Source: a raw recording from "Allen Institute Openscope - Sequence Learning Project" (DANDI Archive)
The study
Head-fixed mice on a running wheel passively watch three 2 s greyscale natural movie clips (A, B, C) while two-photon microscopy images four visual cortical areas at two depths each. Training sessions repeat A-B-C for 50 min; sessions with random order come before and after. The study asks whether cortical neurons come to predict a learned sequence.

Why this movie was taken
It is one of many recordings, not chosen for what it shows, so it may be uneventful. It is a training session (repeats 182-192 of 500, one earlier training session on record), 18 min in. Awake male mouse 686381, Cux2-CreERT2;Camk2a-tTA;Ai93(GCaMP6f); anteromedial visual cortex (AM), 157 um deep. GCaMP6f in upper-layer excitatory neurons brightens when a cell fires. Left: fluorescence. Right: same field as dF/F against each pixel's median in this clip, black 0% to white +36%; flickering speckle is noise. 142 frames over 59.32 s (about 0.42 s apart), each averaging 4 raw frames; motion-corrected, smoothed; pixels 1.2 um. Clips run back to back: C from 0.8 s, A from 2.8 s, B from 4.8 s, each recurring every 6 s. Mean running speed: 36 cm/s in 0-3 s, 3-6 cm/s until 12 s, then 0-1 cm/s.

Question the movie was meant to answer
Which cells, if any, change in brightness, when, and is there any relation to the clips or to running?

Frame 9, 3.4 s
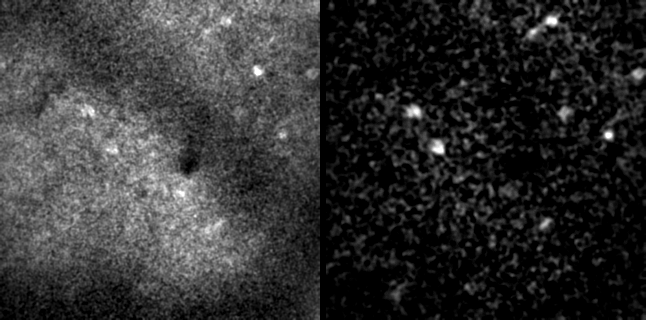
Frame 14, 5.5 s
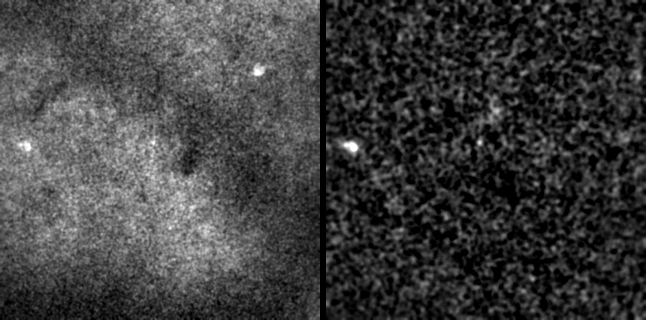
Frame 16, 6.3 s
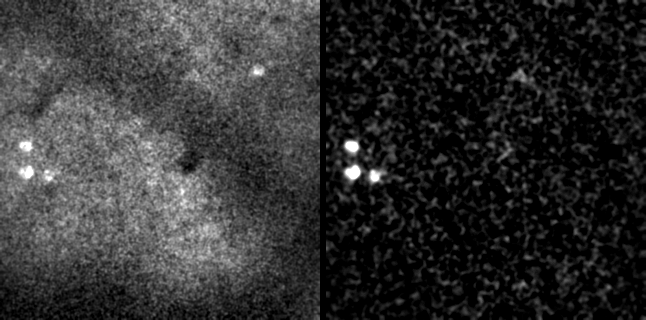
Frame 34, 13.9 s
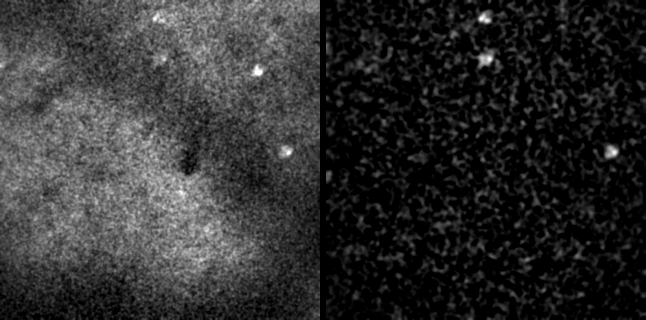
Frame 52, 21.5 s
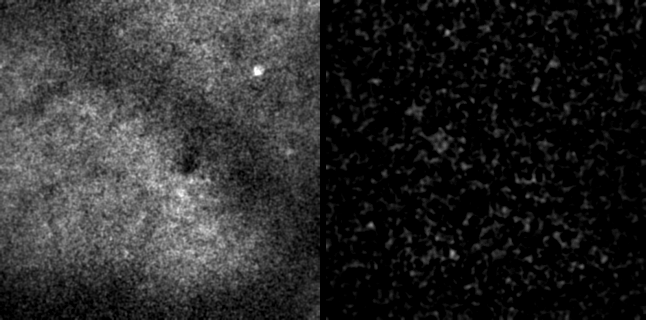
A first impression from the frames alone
Cells classed as active only during running probably respond faintly at the same phase of A at rest. Seen: at 3.4 s (0.6 s into A) two somata left of centre are bright. At 21.5 s (0.7 s into A), with the mouse nearly still, two faint diffuse patches lie at about the same two positions with the same spacing; the upper position is perhaps faint again at 40.0 s. At 15.1 s (0.3 s into A) a faint patch sits on the paired spots near the top that were lit at 2.9-3.4 s. My notes counted these as early-only. Inference: the early cells may be A-tuned neurons whose gain fell sharply after running, not a separate running-driven set. That would make the state effect multiplicative. Each faint event is near the noise, but two matched positions at one phase make chance less likely.

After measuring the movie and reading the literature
Two of seven cells keep weak clip preference
Of seven cells that lit up in one clip just as a mouse stopped running, two also tended to light up, far more weakly, at the same moment of that clip while the mouse sat still, and the other five did not do so securely.

The first reader asked whether cells lit only as the mouse finished a run are a separate running-driven group, or clip-A cells that fade at rest. The test that would settle it, all A repeats of the session sorted by speed, could not be run on these one-minute excerpts. The evidence first offered also fails: the two faint patches at 21.5 s are no better than chance as a pair, since 41% of equally spaced control pairs match them within the same rest phase.

Better evidence supports a narrower reading in 2 of the 7 cells that peaked early in that A clip. The upper of two spots near the top margin responds again in several later A clips, +9.5% on average at rest against 59% early (p 0.0017). The upper left cell averages +4.3% against 54% (p 0.0105, which alone does not survive correction for seven cells). The other five, including the lower left cell and the lower top spot, show no secure rest response here.

The same field was imaged on other days. In movie 062 the mouse ran once; both cells gave their largest of ten A responses in that run (p 0.003 each), with a still response at the same phase in the left cell (p 0.003) but only p 0.064 in the top cell. In random order, with the mouse still, three of seven cells (these two and the lower left cell) preferred A over all other clips (permutation p 0.0001-0.0003), though not in every A. Four of seven were secure in neither movie.

Seen: A preference without running in three of seven cells, and larger responses near a run in two. Against: the lower left cell stayed silent in the running A of 062, so running does not raise every A cell; the top cell's decline over repeats was gradual; the first response came at run offset. Untested: whether running, arousal, gaze or chance enlarged the responses. With one bout per excerpt, chance coincidence remains about 20% likely.

'Multiplicative' is not supported: over 21 early sites, rest and early amplitudes hardly correlate (0.13), and among rest-selected sites some rise and some fall near running. That matches the nearest paper opened, PMC8967903, which reports mixed-sign running modulation in AM. PMC8397750 reports time-stable, gain-variable movie responses in V1. What is left as new is a small instance: two cells matched in phase across rest, run and random order.

A less ordinary idea, that repetition suppresses these cells and running lifts it, is not excluded but fits only two of three A cells; I give it 8%. No source paper was found.

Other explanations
(a) Noise: accounts for the frame-52 pair and the lower patch. For c1 unlikely once the three movies are taken together, about 7%; excluded for top1.

(b) Running-only set: rejected for c1, c2 and top1 (3 of 7), which fire to A at rest in 078. Not rejected for the other 4 of 7, but nor do these fire securely in the running A of 062 (p 0.06-0.65), so they may be single unrelated events.

(c) Arousal, pupil or gaze around a bout in place of locomotion: cannot be separated; about 45% that this is the effective variable.

(d) Repetition or predictability suppresses A responses at rest in the fixed sequence, random order with grey gaps restores them: fits 078, but day, depth (171 against 157 um), gaps and place in the session all differ. About 20% as a contributor; no test was possible.

(e) Ordinary trial-to-trial variability or slow drift that happened to coincide with runs: about 20%. Weakened by the largest response falling in the running A in both movies for c1 and top1, and by population events bunching at the run in both (24 and 23 per 3 s in 046; 25 and 15 in 062). Strengthened by top1's gradual decline and by one bout per movie.

(f) Axial motion: structural correlation run-rest 0.851 against rest-rest 0.862 (046), 0.898 against 0.905 (062). About 3%; a small axial shift is not excluded.

(g) Screen-light leakage: broad, removed by the annulus. About 1%.

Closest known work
Nearest: PMC8967903 (opened, passages): Allen Brain Observatory calcium data, six areas including AM; running modulates many neurons with both signs, more during stimuli than without. Same: stimulus-related, mixed-sign running modulation in AM excitatory cells. Differs: population statistics, not single cells followed at one clip phase over sessions.

PMC12796763 (opened, passages): locomotion enhances visual speed encoding in AM and PM. Differs: Neuropixels, dot motion.

PMC8397750 (opened, passages): V1 movie responses are episodes stable in time and variable in gain across weeks. Same: fixed phase, changing amplitude. Differs: V1, change over weeks; behaviour as cause left open.

Left as new: only an instance, two AM cells with matched phase at rest, near runs and in random order. Not opened (abstracts only): PMC5030095, PMC11575896; PMC10849505, PMC12803279, relevant to rival (d).

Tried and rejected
Matched-pair argument at 21.5 s: fails against shifted pairs. Common multiplicative factor: not supported; early-selected sites are biased by selection, hence the rest-selected check. My first reading of c2 as not A-selective: corrected by a check (078 permutation p 0.0001), though it starts before A in 046 and is absent in 062. top2 A-locking in 062: p 0.004 with one phase, 0.052 with another, nothing elsewhere; not secure. Lateral drift: none. Repeated frames: 142 unique. Saturation 0.03% of pixels.

Could processing produce it? Averaging four raw frames (0.42 s) blurs onset and limits phase matching to about one frame. The dF/F median baseline cannot create A-locking, and rest tests used the left panel. Annulus subtraction can create small negative or positive values near active cells, but off-cell nulls used the same procedure. Excerpting matters most: 59 s with one run bout each, so 'larger near running' could be a product of the excerpt. Site alignment between sessions is by image registration (local correlation about 0.66-0.83 for the four named cells), not authors' cell matching.

